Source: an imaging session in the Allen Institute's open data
# Strong gratings turn down most of the inhibitory cells in a patch of visual cortex

Inhibition is usually pictured as a brake that presses harder as input grows. In the upper layers of this mouse's primary visual cortex, most inhibitory neurons did the reverse. Of 533 cells, 82% became less active as the contrast of a drifting grating rose, and they were more active in front of an empty grey screen than in front of a strong pattern. Only 11% followed contrast upward. Strong stimulation shifted activity from a large, continuously active population to a small, stimulus-bound one.

The mouse added experiments of its own. It sat quietly while gratings set its cortex ringing at about 4 Hz, grew restless, and then ran for 14 minutes at a stretch. Near the end it stopped running, and within seconds every detectable visual response disappeared, although the cells stayed active.

## The circuit and the experiment

Cortical inhibitory neurons fall into a few families. Parvalbumin (PV) cells inhibit the cell bodies of excitatory neurons. Somatostatin (SST) cells inhibit their dendrites, and also other inhibitory cells. VIP cells mainly inhibit SST cells, and Lamp5 cells supply much of the inhibition in layer 1. In this five-month-old female, the calcium indicator jGCaMP8s was targeted to inhibitory neurons of all families. The recording does not tell them apart and contains no view of the excitatory population, so every family name attached to these cells below is a guess.

A two-photon microscope followed eight planes, each 400 µm wide, from 38 to 316 µm deep, about 11 times a second for an hour. The head-fixed mouse stood on a running disc and had no task, so the session says nothing about learning. It was shown 1,095 gratings drifting in eight directions, each for 2 s with 1 s of grey between. Two blocks varied contrast from 5 to 80% at a drift rate of 1 Hz. Two varied drift rate from 1 to 15 Hz at 80% contrast. Six minutes of grey divided the session.

Activity is given as ΔF/F, the percentage by which a cell's fluorescence exceeds its baseline, and differences are given in percentage points. The logged stimulus times ran 20 s early and were realigned to the cells' responses. Absolute latencies are good to about 0.1 s. No pupil or eye record was available.

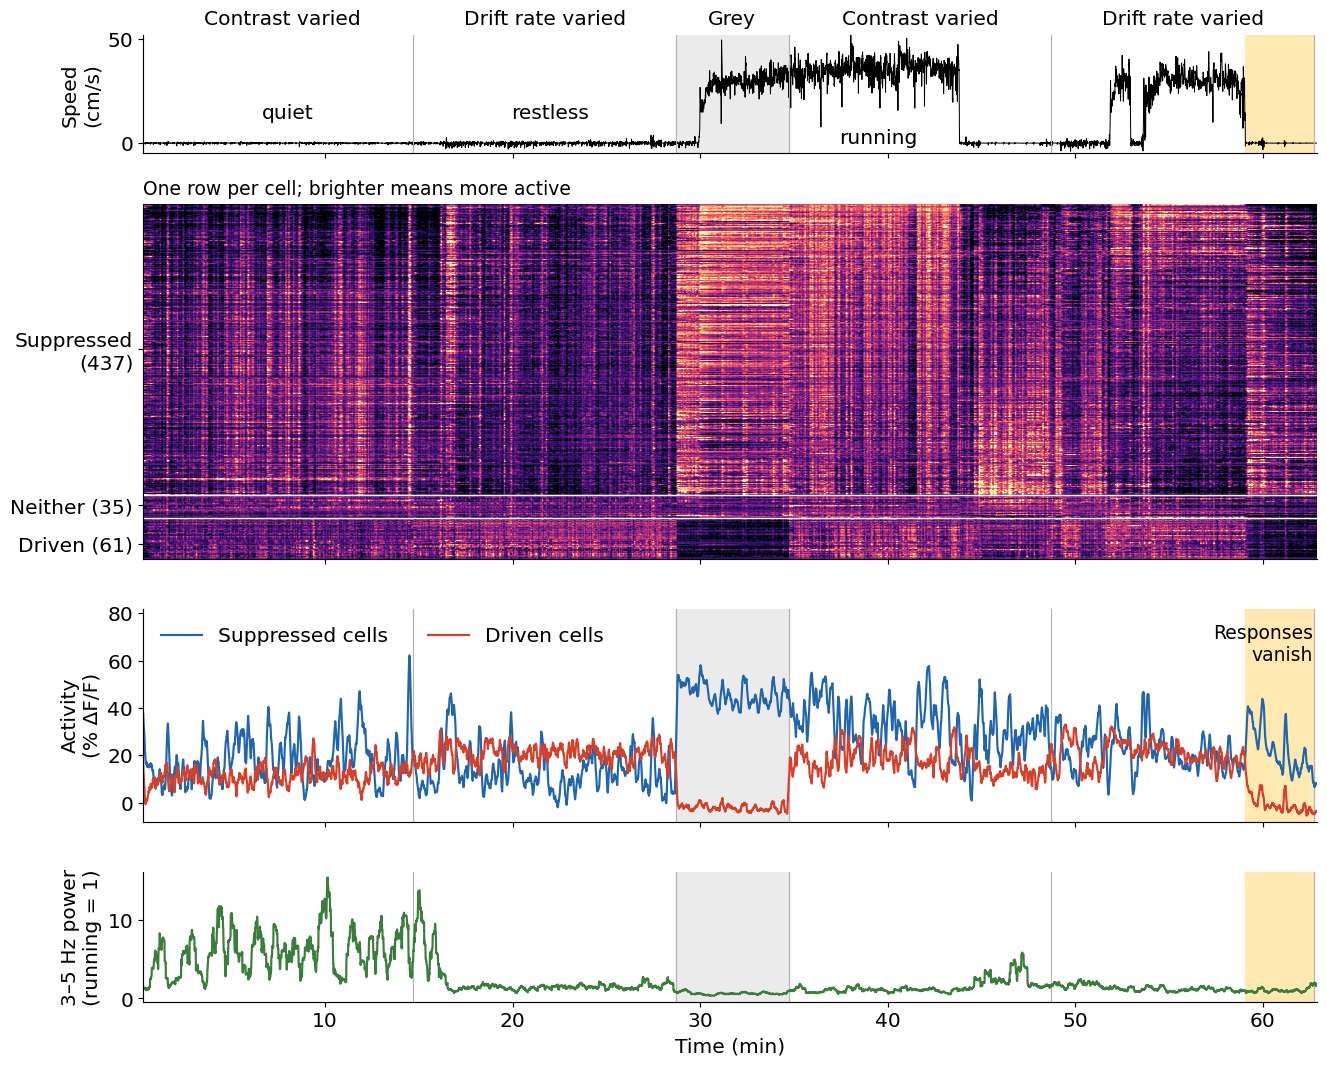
The overview shows three kinds of behaviour. For 16 minutes the mouse was quiet. For the next 14 it was restless, rocking the disc about three times as much without going anywhere. It then ran in three bouts, at a median 32 cm/s, for a third of the session in all. The sharpest change in the cells, however, came when the gratings gave way to grey.

## 1. Four cells in five are suppressed by contrast

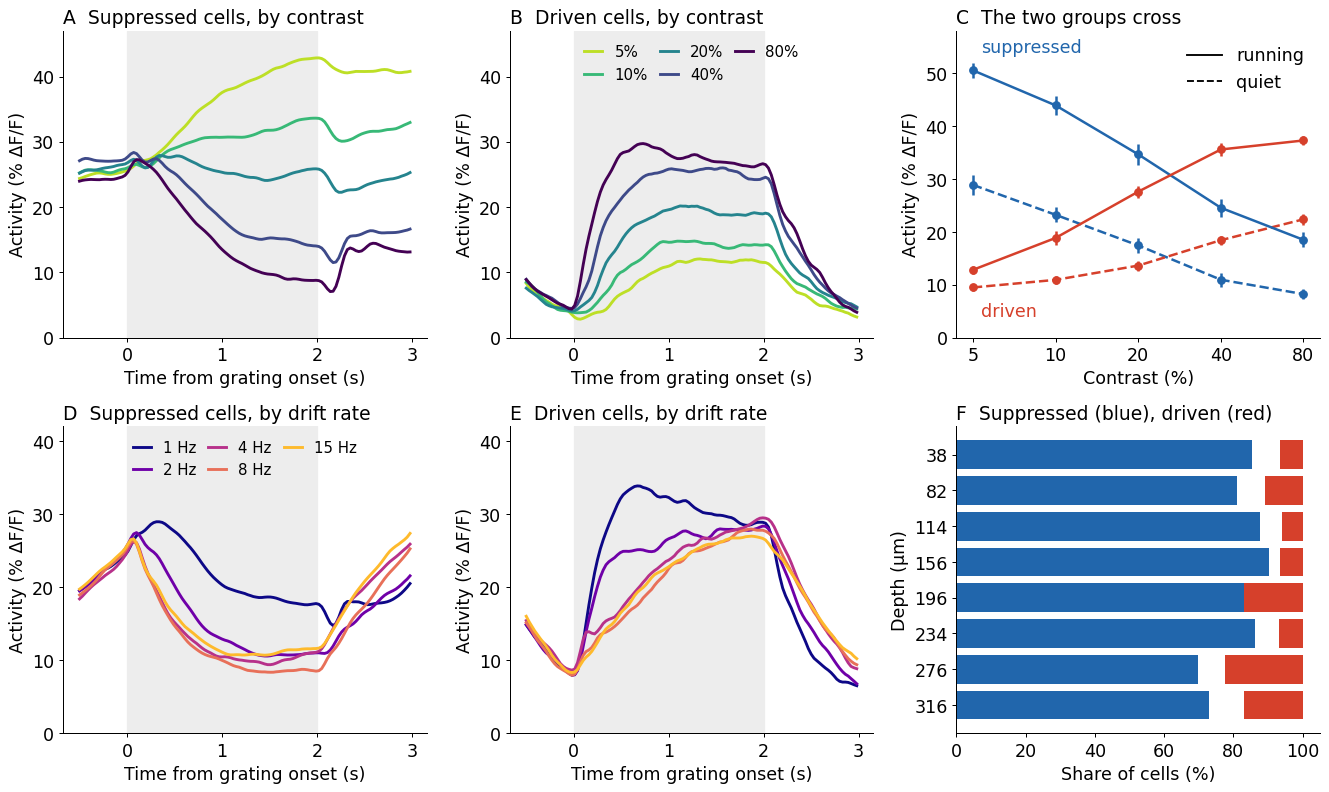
After a grating's first half second, activity fell with contrast in 437 cells, called suppressed here, and rose in 61, called driven. The other 35 showed no trend beyond that of shuffled trials. From 5 to 80% contrast, the suppressed cells dropped from 39 to 12% ΔF/F while the driven cells climbed from 11 to 28% (panels A to C). The average over all cells fell by more than half.

The majority was excited by the faintest gratings. Compared with the 13 blank trials scattered through these blocks, 5% contrast raised its activity by 7.5 ± 2.1 points. Ten per cent contrast made no difference, and 80% lowered it by 18 points.

The grey period confirmed the division independently. When the gratings stopped, with the mouse not yet running, the suppressed cells rose from 11 to 50% ΔF/F, and 94% of them took part. They were still at 44% nearly six minutes later, by then during running, so this was no passing rebound. The driven cells fell from about 21% to baseline and stayed there.

Each cell's dependence on contrast was similar in the quiet first block and during running half an hour later (correlation across cells 0.83). Suppression dominated at every depth, including 85% of cells in layer 1 (panel F). Driven cells were twice as common in the four deeper planes as in the four upper ones, 16% against 8%.

Could the cells merely reflect the neuropil, the surrounding mesh of labelled axons and dendrites, which also dimmed? Between ignoring its light and subtracting all of it, the suppressed share ranged from 90 to 77% and the driven share from 6 to 15%. The most distinct suppressed cell bodies lost five times as much light as an equal area of neuropil, too much for contamination. With fast gratings the neuropil's dimming was largely complete in half a second, probably too soon for a shadow from blood vessels.

Other work supplies part of an explanation. With similar gratings, VIP cells respond to low contrast and are suppressed by high contrast, while SST cells prefer high contrast (Millman et al., 2020, eLife). The driven cells may therefore be largely SST cells. But VIP cells are a minority of interneurons and are unlikely to make up 82% of this sample. In a study of genetically identified cells shown brief, smaller gratings, most families were predominantly excited (Bugeon et al., 2022, Nature). Suppression here probably extends across several families. One plausible reason is that a prolonged strong grating lowers the local excitation on which they all depend. Millman and colleagues did find that layer 2/3 excitatory cells, as a population, respond more to low contrast than to high.

## 2. The minority rises first, and the majority recovers slowly

At 1 Hz, the difference between strong and faint gratings reached half its peak after a median 0.20 s in driven cells and 0.80 s in suppressed cells. The middle halves of the two groups lay far apart, at 0.14 to 0.26 s and 0.72 to 0.88 s. Contrast also hastened the driven cells, whose half-rise shortened from 0.7 s at 5% contrast to 0.2 s at 80%.

Some suppressed cells were excited first. During running, 115 of them gave a brief extra response in the first quarter second of a strong grating, about half as many with all neuropil light subtracted. Only 11 did so detectably when the mouse was quiet. These cells probably receive visual excitation that something later overrides.

Suppression outlasted its cause. In 11 blank trials after gratings of 2 to 15 Hz, the majority needed 1.3 s to recover halfway. In four after strong 1 Hz gratings it needed about 2.4 s. The contrast of the previous grating had about half as much influence on these cells' fluorescence as the contrast on the screen. In driven cells it had less than a tenth as much.

The sequence suggests fast feedforward excitation followed by slower suppression within the network. Part of the slowness belongs to calcium, however. Allowing for a decay time of 0.5 s, about what these cells showed when abruptly suppressed, shortens their lag to 0.4 s and the previous grating's influence to under a third. A decay slower than a second would nearly erase that influence, so the delay is firmer than the memory.

## 3. Fast gratings suppress more while driving less

The simplest circuit would have the driven cells inhibit all the others. If that were the whole story, more drive should always mean more suppression. Drift rate broke this link (panels D and E above).

Gratings at 4 to 15 Hz held the suppressed cells at 10 to 12% ΔF/F, against 20% at 1 Hz. Yet they excited the driven cells less, to about 24% against 31%, mainly by removing their early peak. The minority also lost its head start. Both groups began to change almost together, and in fluorescence suppression was half complete at 0.4 s, while the driven cells took 0.6 to 0.7 s to rise halfway.

Trial-to-trial fluctuations gave that circuit little support. The two groups were only weakly opposed during the long run (correlation −0.15), nearly unrelated in the quiet period and the later runs, and rose together in the restless period (+0.61). The weak values changed sign with the amount of neuropil light subtracted. The driven group's average activity therefore does not explain the suppression, though 13 of its members responded more to fast gratings and could supply extra inhibition. Loss of excitation, or inhibition from cells below the imaged volume, may also contribute.

Of 407 cells that distinguished drift rates, 325 were most active, usually meaning least suppressed, at the slowest. A separate set of 73 was most active at 8 or 15 Hz. These made up 7% of cells in the top three planes, 11 to 21% in the next four and 32% in the deepest, perhaps because it lies nearest the thalamic input to layer 4.

Context seemed to matter too. During running, an 80%, 1 Hz grating pushed the majority down to 15% ΔF/F in its final second when it appeared among fainter gratings. The same grating left them at 26% when it appeared among strong, fast ones. The driven cells responded about equally in both settings. The suppressive pathway may adapt to sustained high contrast, though the first pair of blocks showed this less clearly and, with blocks in a fixed order, a slow change of state could do the same.

## 4. In the quiet mouse, gratings set off a 4 Hz rhythm

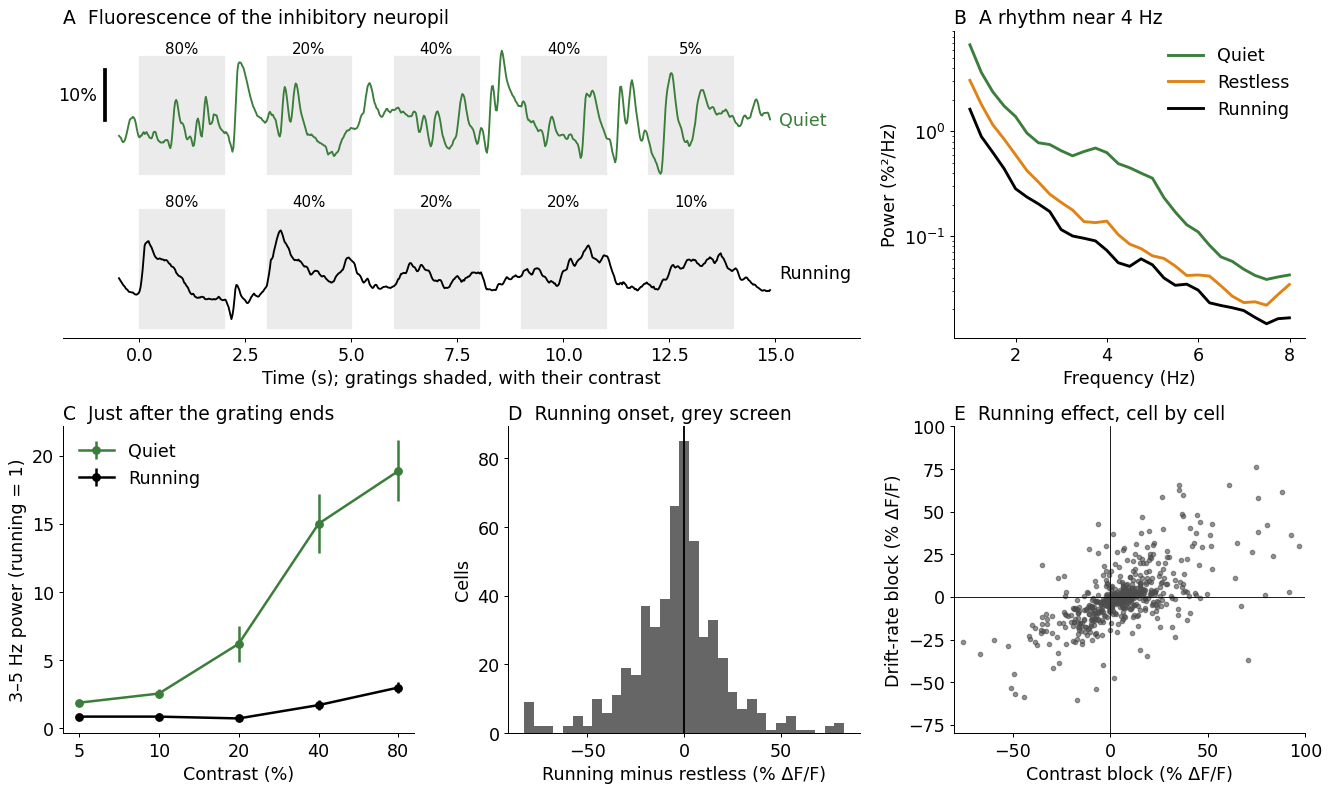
During the first 16 minutes, the inhibitory neuropil broke into short bursts of oscillation, with a modest spectral peak near 3.7 Hz (panel B; panel A shows a strong stretch). Power between 3 and 5 Hz was 5.6 times that during running with the same set of stimuli, against about three times for slower and faster fluctuations. Cell bodies took part weakly: 88% fluctuated in this band together with cells in other planes (median correlation 0.11), or 44% with all neuropil light subtracted.

Bursts occurred during gratings, but the strongest trigger was the disappearance of a strong one. In the following second, power was ten times greater after 80% contrast than after 5% (panel C). Part of that figure reflects a single sharp dip and rebound, which survived in smaller form during running.

The rhythm ended long before locomotion began. As the mouse turned restless, its power fell more than sixfold within one stimulus block. It partly returned around minutes 45 to 48, when the mouse was again very still. Brain movement is an unlikely source, since the rhythm was not locked to the motion of the disc and was weak when the mouse moved most.

Visually evoked 3 to 5 Hz oscillations are known in mouse visual cortex (Einstein et al., 2017, Journal of Neuroscience) and have been tied to the loop between thalamus and cortex (Nestvogel and McCormick, 2022, Neuron). The bursts here are probably that rhythm, reaching much of the inhibitory population. A mouse that is not running can be in at least two quite different cortical states.

## 5. Running changes which inhibitory cells are active

Compared with the quiet opening block, running raised mean activity by 16 points and widened both groups' range of response to contrast. That range grew from 21 to 32 points in suppressed cells and from 13 to about 25 in driven cells. This agrees with reports that locomotion raises the activity of VIP, SST and PV cells during visual stimulation (Pakan et al., 2016, eLife).

Around four starts and stops during gratings, half a minute of running lay 10 to 12 points above the adjoining stillness. Over whole blocks the gain was smaller: 6 points against the stillness after the long run, and nil in the last block, where activity sank as running went on. When the already restless mouse began running in front of the grey screen, mean activity changed little, from 44 to 39% ΔF/F.

Beneath that nearly flat average, 23% of cells rose by more than 10 points and 32% fell by as much (panel D). Similar intervals of steady running typically moved only 7 to 13% of cells that far in each direction. Cells tended to keep their preference for running or stillness from one block to the next (rank correlation 0.65, panel E). That preference was almost unrelated to their response to contrast, so the suppressed majority contains cells of both kinds.

Cells most tied to the quiet-state rhythm tended to lose activity when running began on grey (rank correlation −0.34), though this link was weak or absent during gratings. Bugeon and colleagues found a similar relation across genetically defined subtypes, whose state preferences also tracked their acetylcholine receptors. A reasonable guess is that arousal supplies much of the general increase, and that running also shifts activity between subtypes. With only three bouts, slow drift and small shifts of focus with posture cannot be excluded.

## 6. Ten cells report contrast or running, but direction takes many more

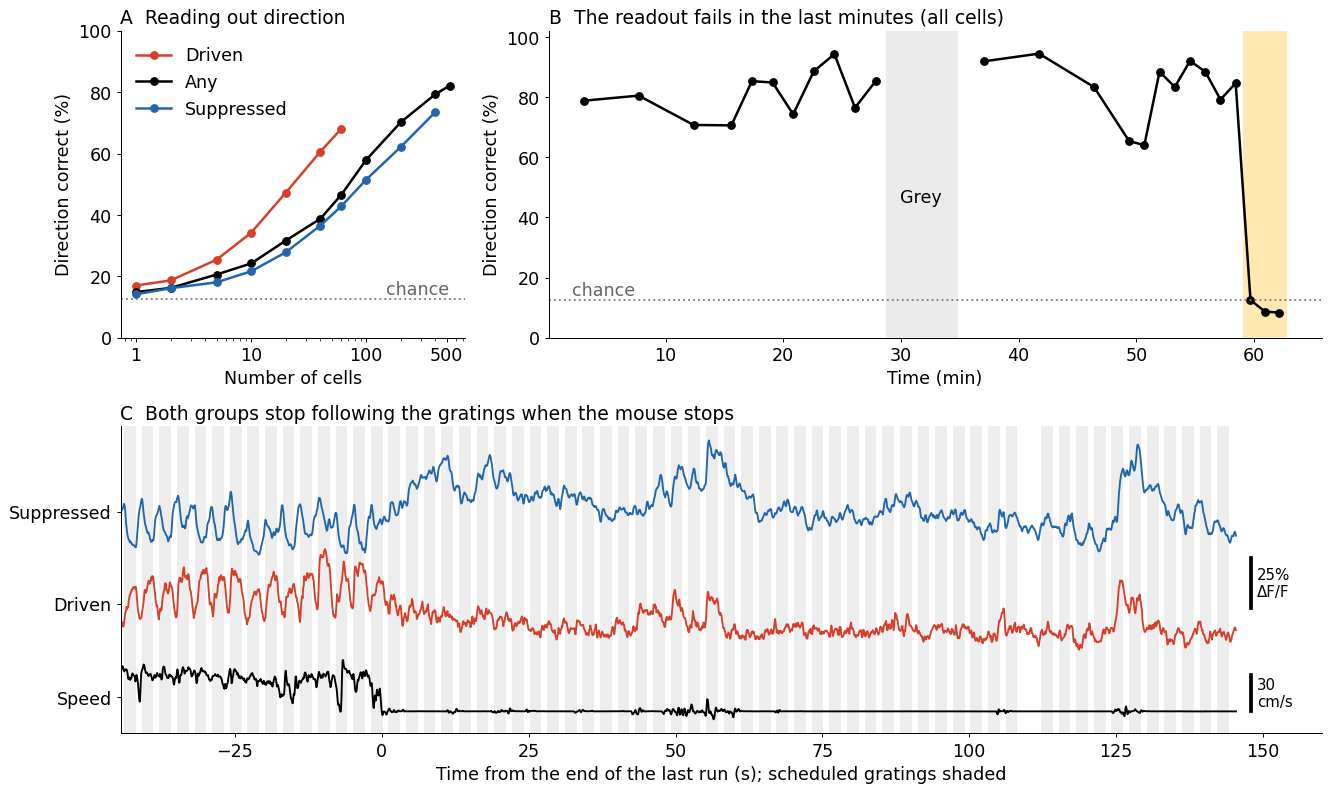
On trials withheld from training, a linear readout of ten random cells told 5% from 80% contrast 91% of the time, but two perpendicular directions only 68%. Ten cells also told running from stillness 85% of the time, even when the readout was learned in another block, once each block's average was removed.

Direction was thinly spread. From the change in activity caused by a strong grating, where chance is 12.5%, 20 cells gave 32% correct, 100 gave 58% and all 533 gave 82% (panel A). The 61 driven cells alone reached 68%, against 43% for as many suppressed cells. Still, the whole suppressed group reached 74%, so its fall in activity preserves a pattern specific to the stimulus. Even at 5% contrast, the full population identified direction on 60% of trials in the quiet block and 73% during running, though on only 35% of the few trials after the run.

Interneurons are thought to pool many differently tuned excitatory neighbours. Such pooling would keep shared signals like contrast and state, and leave only small biases for direction. The surrounding tissue carries such biases too. Read from the level of activity instead of its change, the cells gave 93% correct and the neuropil alone about 80%.

## 7. For the last 3.7 minutes the cells stop responding to the screen

At minute 59 the mouse ended its last run. Within a few seconds both groups stopped following the gratings, and they did not resume (panels B and C above). Over the preceding 71 gratings, 361 cells had been significantly excited or suppressed. Over the final 71, none was. Direction readout fell from 83% to 10%, which is chance, and no shift in assumed stimulus timing rescued it.

The imaging had not failed. Mean cell brightness changed by 1%, and both groups still surged together when the mouse fidgeted. The driven cells otherwise lay at baseline, as they had in front of the grey screen. The suppressed group did not hold its grey-screen level: it rose to 35% ΔF/F, then sank to 15%. Twenty-eight of its cells nonetheless stayed at a level they had rarely sustained before.

Stillness alone does not explain this, because earlier stationary trials in the same block gave 66% correct, and the quiet first minutes had also left responses intact. The driven cells behaved as if patterned input had been cut off. The best guess, given that the loss coincided with a change in behaviour, is that the eye closed or became covered. A display failure would look much the same, and without an eye record the cause stays open.

## What this adds up to

In this one mouse, upper-layer inhibitory cells fell into two groups. A large population was active with a blank or faint scene, withdrew under strong patterns and returned over a second or two. A small, somewhat deeper population needed patterned input, responded quickly and carried more information about direction per cell. Behavioural state cut across this division, predicting whether the network oscillated and which members of the majority were most active.

Fewer active inhibitory cells need not mean less inhibition of excitatory neurons, because many interneurons inhibit one another and a few strong cells can outweigh many weak ones. Calcium imaging also favours cells with large fluorescence changes and may under-represent fast-spiking PV cells. The open question is the molecular identity of the 437 suppressed cells. If they include many PV and Lamp5 cells, suppression by contrast belongs to the upper-layer network as a whole and is no speciality of VIP cells.

